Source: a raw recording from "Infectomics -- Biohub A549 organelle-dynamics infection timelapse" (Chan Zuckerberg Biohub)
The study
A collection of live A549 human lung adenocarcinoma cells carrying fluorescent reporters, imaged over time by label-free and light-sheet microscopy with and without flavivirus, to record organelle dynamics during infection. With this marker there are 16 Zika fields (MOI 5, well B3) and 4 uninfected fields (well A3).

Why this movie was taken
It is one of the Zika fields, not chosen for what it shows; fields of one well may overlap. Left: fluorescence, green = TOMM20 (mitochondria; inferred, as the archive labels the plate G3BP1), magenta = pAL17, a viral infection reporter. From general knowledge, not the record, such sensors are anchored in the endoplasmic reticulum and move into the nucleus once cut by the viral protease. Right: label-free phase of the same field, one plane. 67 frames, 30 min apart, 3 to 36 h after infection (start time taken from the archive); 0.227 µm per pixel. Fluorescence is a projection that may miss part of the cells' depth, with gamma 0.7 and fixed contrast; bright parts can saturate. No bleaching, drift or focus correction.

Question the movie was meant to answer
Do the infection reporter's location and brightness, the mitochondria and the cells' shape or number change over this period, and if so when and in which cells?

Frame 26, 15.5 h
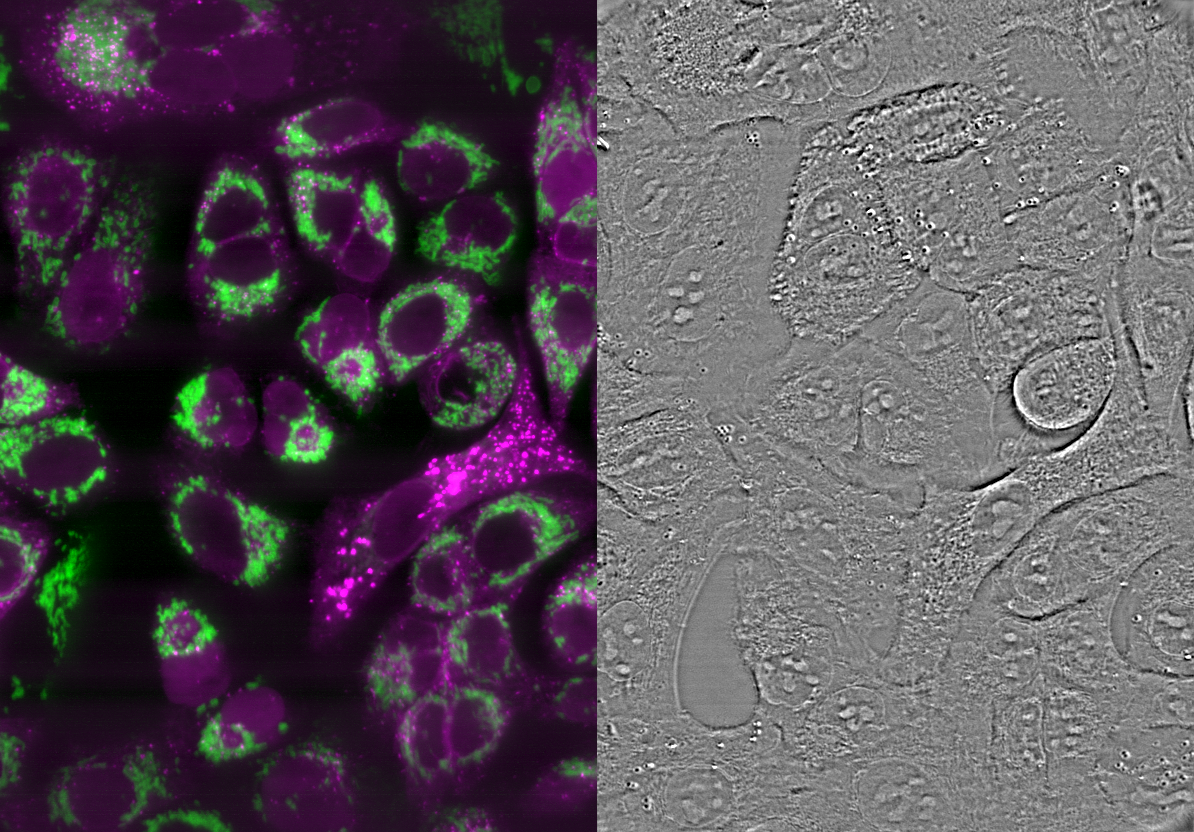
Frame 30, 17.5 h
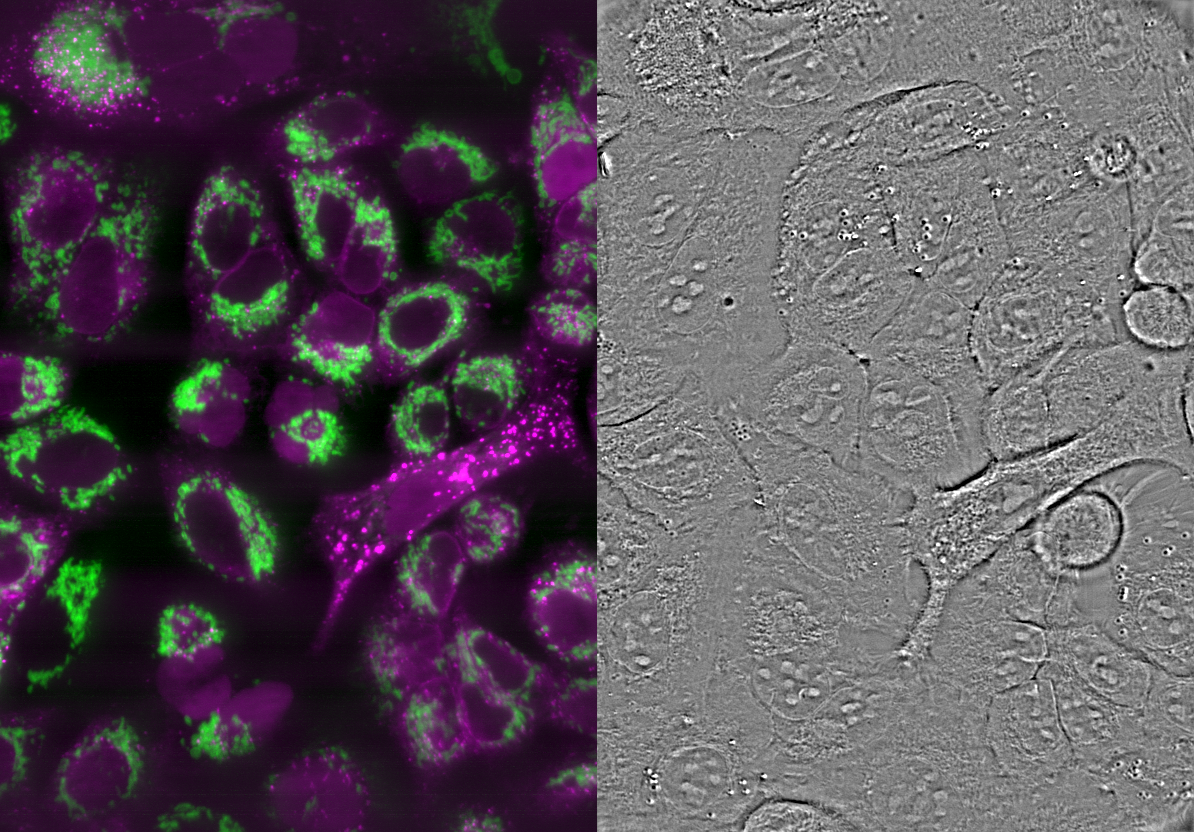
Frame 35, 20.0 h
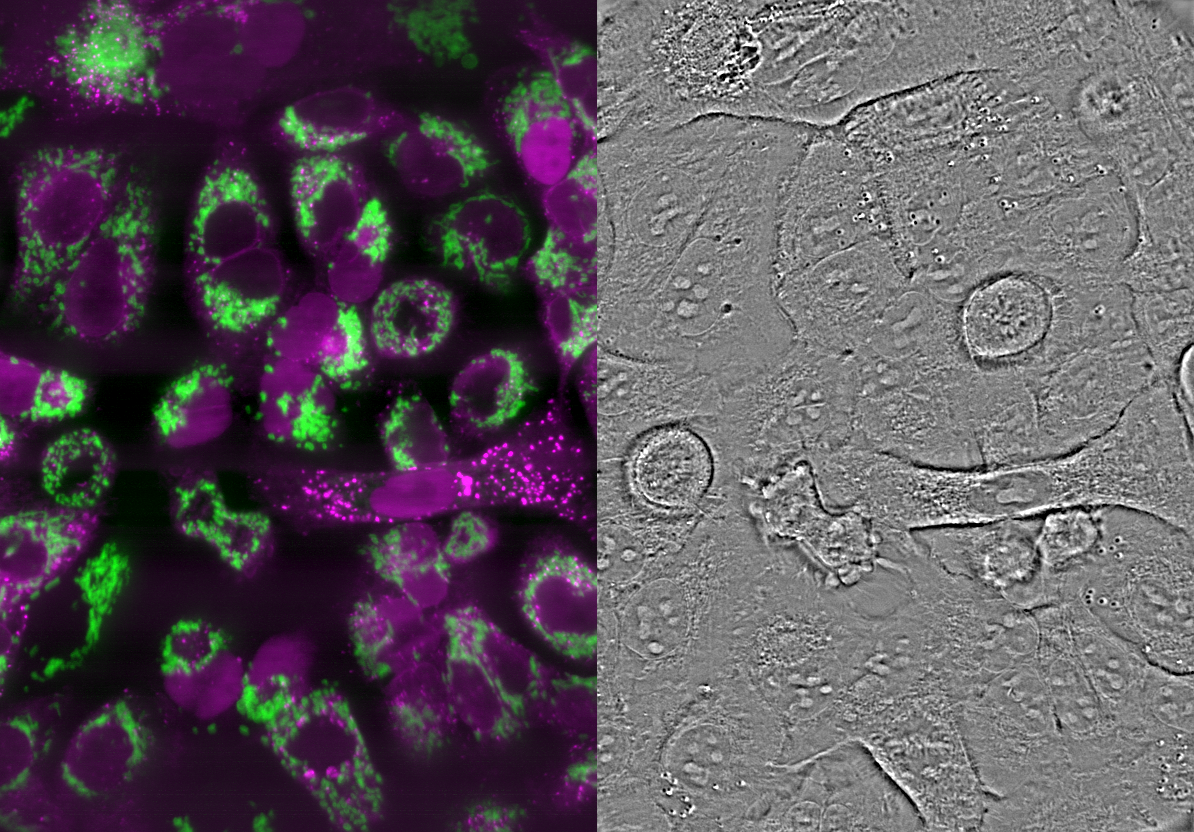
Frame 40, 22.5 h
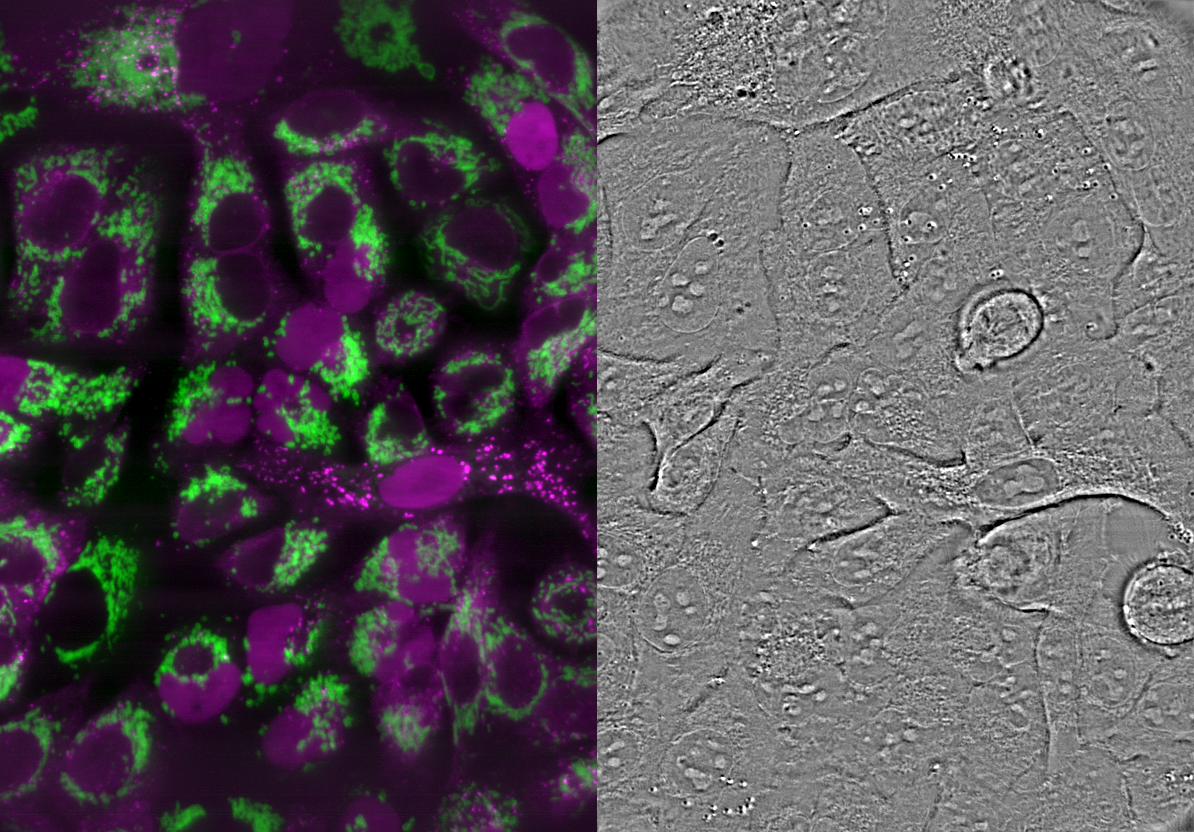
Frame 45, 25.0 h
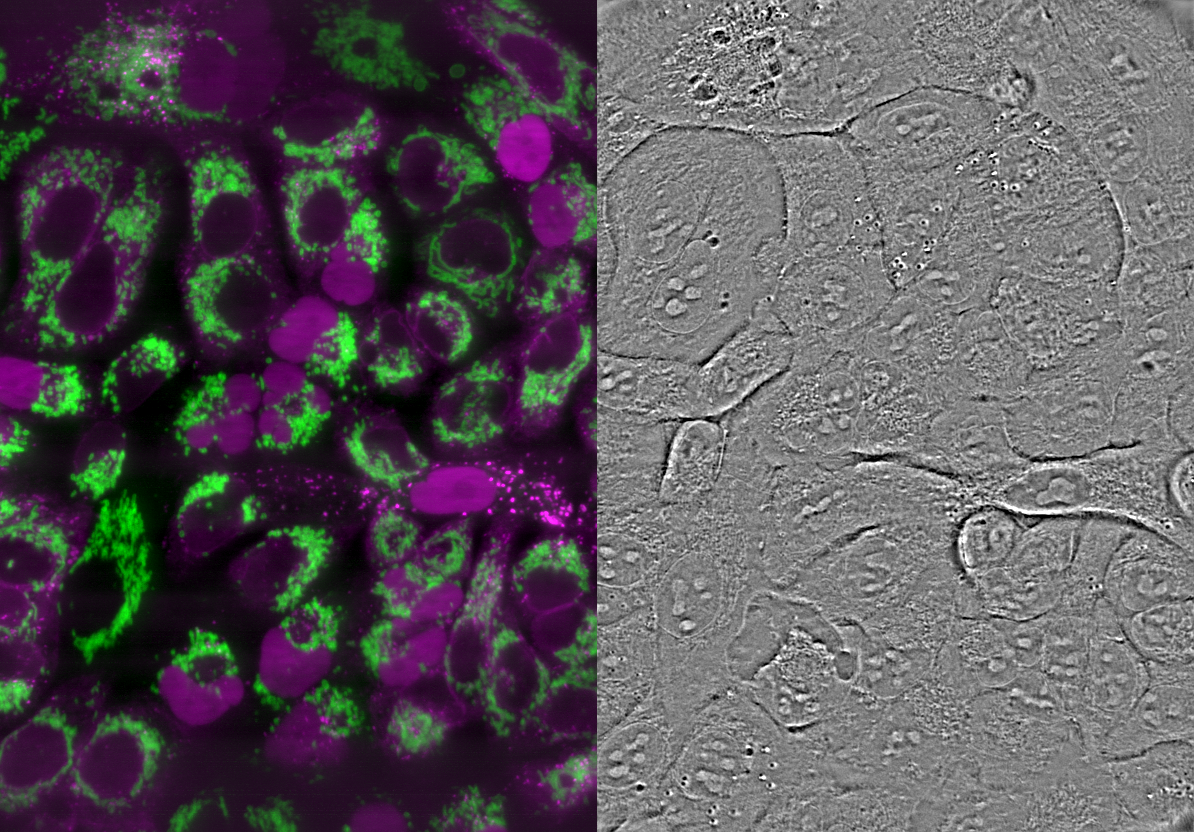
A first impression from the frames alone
The juxtanuclear mitochondria-free zone starts full of reporter puncta, later empties, and the nucleus curves around it. Seen: from about 14 h, one hour after birth, mitochondria ring a round zone containing reporter puncta. By about 27 to 36 h the ring and kidney-shaped nucleus persist, but the zone is nearly reporter-free apart from a few rim dots. The zone therefore changes content while keeping its place. Known: flaviviruses gather ER membranes beside the nucleus, and centrosome, Golgi and recycling endosomes also sit there. Inference: a normal centrosome/Golgi region may be converted into a replication compartment, with the membrane-bound reporter lost from it as it is cleaved. That would explain both the post-mitotic origin and the later nuclear indentation.

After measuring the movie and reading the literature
Reporter-filled pocket beside infected nuclei gradually empties
In all five Zika-infected cells that were traced, a mitochondria-ringed pocket beside the nucleus that began full of reporter-labelled dots lost most of them over roughly 8-14 hours; a similar pocket in one uninfected cell kept its dots by eye.

Not tested first: nothing here marks viral RNA, NS3, ER, Golgi or centrosome; no mock pocket was measured over time; and nuclear denting was judged by eye. The identity of the zone and the cause of its emptying are inferences.

What is seen: a pocket beside the nucleus, ringed by mitochondria, starts with reporter puncta and loses most of them. This happened in 5 of 5 traced cells from two Zika fields, chosen because the pocket was visible. In the left sister, zone signal fell from 343 to about 80, the background level, mostly between 15 and 24 h, while the ring persisted to 36 h. Emptying is not universal: 4 of 12 late gallery picks beside filled nuclei still had 3-5 spots, and two traced zones ended above background.

Two parts of the original reading fail. The zone does not always keep its place: the right sister's ring broke up and reformed across the nucleus. Nor does it start after mitosis: the mother had a puncta-rich pocket at 3 h, and two cells that never divide in field_B_3_000002 follow the same course.

A followed mock cell has a small puncta-filled pocket beside an indented nucleus for more than 20 h, without visible emptying. Pocket and dent alone are thus not signs of infection. Mock field puncta fell 12-19% (about 30% from peak), less than the 80-95% in traced zones, so bleaching alone is unlikely.

The cause is less clear. Coat and zone decline together in 2 of 3 measured cells, as cell-wide cleavage predicts. In the left sister, however, the coat fell first and then kept reporter while the zone emptied. Nuclear signal rose during emptying in only 1 of 3 cells; the left sister's nuclear mean stayed flat from 16 to 23 h and rose later. Direct transfer from pocket to nucleus is therefore not shown.

Display effects: gamma was inverted before measuring. Saturation would underestimate the early signal. The projection may omit depth or add signal from above and below, so a zone could look emptier by moving out of the slab; the sharp surrounding ring argues against this in the left sister but does not exclude it. Hand-placed centres and 30-min sampling add error.

The nearest known result is PMC8699624: a toroidal, centrosome-associated Zika viroplasm with a bean-shaped nucleus. PMC13288479 shows clustering at the MTOC in A549. The structure is known if this is it. Left as new is only a live single-cell sequence of reporter loss. Centrosome, Golgi and dsRNA staining at matched stages would decide it.

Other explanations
1. Ordinary centrosome/Golgi pocket, no viral conversion, seen only because reporter drains from the cell (about 40%). For: similar pocket and dented nucleus in 1 mock cell; no steady ring growth. Against: large clear zones with crescent nuclei were seen by eye only in Zika fields, not counted.
2. Aggresome at the MTOC, published in Zika-infected A549; not exclusive of the main explanation and not separable here.
3. Zone-specific exclusion of reporter rather than cell-wide loss (about 25%). For: left sister coat retained reporter while its zone emptied. Against: other 2 measured cells.
4. Bleaching as sole cause (about 5%): mock field puncta fell 12-19% start to end, about 30% from peak, against 80-95% in zones; but no mock pocket was measured over time.
5. Zone leaving the projected slab or being covered by another layer (about 10%): mitochondrial ring of the left sister stays sharp, yet depth is unknown.
6. Smooth vacuole: phase shows a granular mound there.
7. Division as cause: rejected.

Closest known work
NEAREST: PMC8699624 (opened, passages). Zika in SNB19: ER condenses into a toroidal viroplasm beside the nucleus (60% toroidal, 19% spherical at 24 h), centrosome closely associated, nucleus concave 'bean-like'. Same: place, timing, round shape, nuclear dent. Differs: identified by markers; no cleavable reporter or mitochondrial ring in the passages read. Left as new: only the live sequence of reporter content in single cells.
PMC13288479 (opened, results section): A549; WNV/Zika vesicles cluster at the MTOC with a vimentin cage by 30 h; mitochondria condense with them (shown for WNV). Differs: fixed cells, no reporter emptying.
PMC10754076 (opened, passages): live Zika ER clusters converge on a perinuclear compartment. Differs: here puncta fill the zone early.
PMC13517270 (opened, passages): compartment around the centrosome, toroidal 96% of the time; Golgi on surface or core.
PMC9640912 (opened, passages): ER-anchored cleavable reporter enters the nucleus from about 8 h in dengue, perinuclear ER rises. Differs: virus, cell, no pocket in passages read.
PMC5850402 (opened, passages): nuclear-translocating Zika reporter, live A549.
PMC7381349 (not opened).

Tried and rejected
Free ring tracking held the left sister but lost the right; replaced by hand waypoints with local refinement. Nuclear solidity: rejected, touching nuclei merged (areas above 6000 px). Nuclear local-maximum measure: early values may catch bright cytoplasm, so two cells are unsafe. Ring detector as a mock-versus-Zika count: rejected, most candidates were gaps or nuclei. The gallery was shuffled but filled nuclei reveal infection, so '20 of 20 filled-nucleus rings were Zika' is circular and is not used as evidence. Second mock candidate: no sustained ring. Damaged Zika movies and two mock movies not opened.

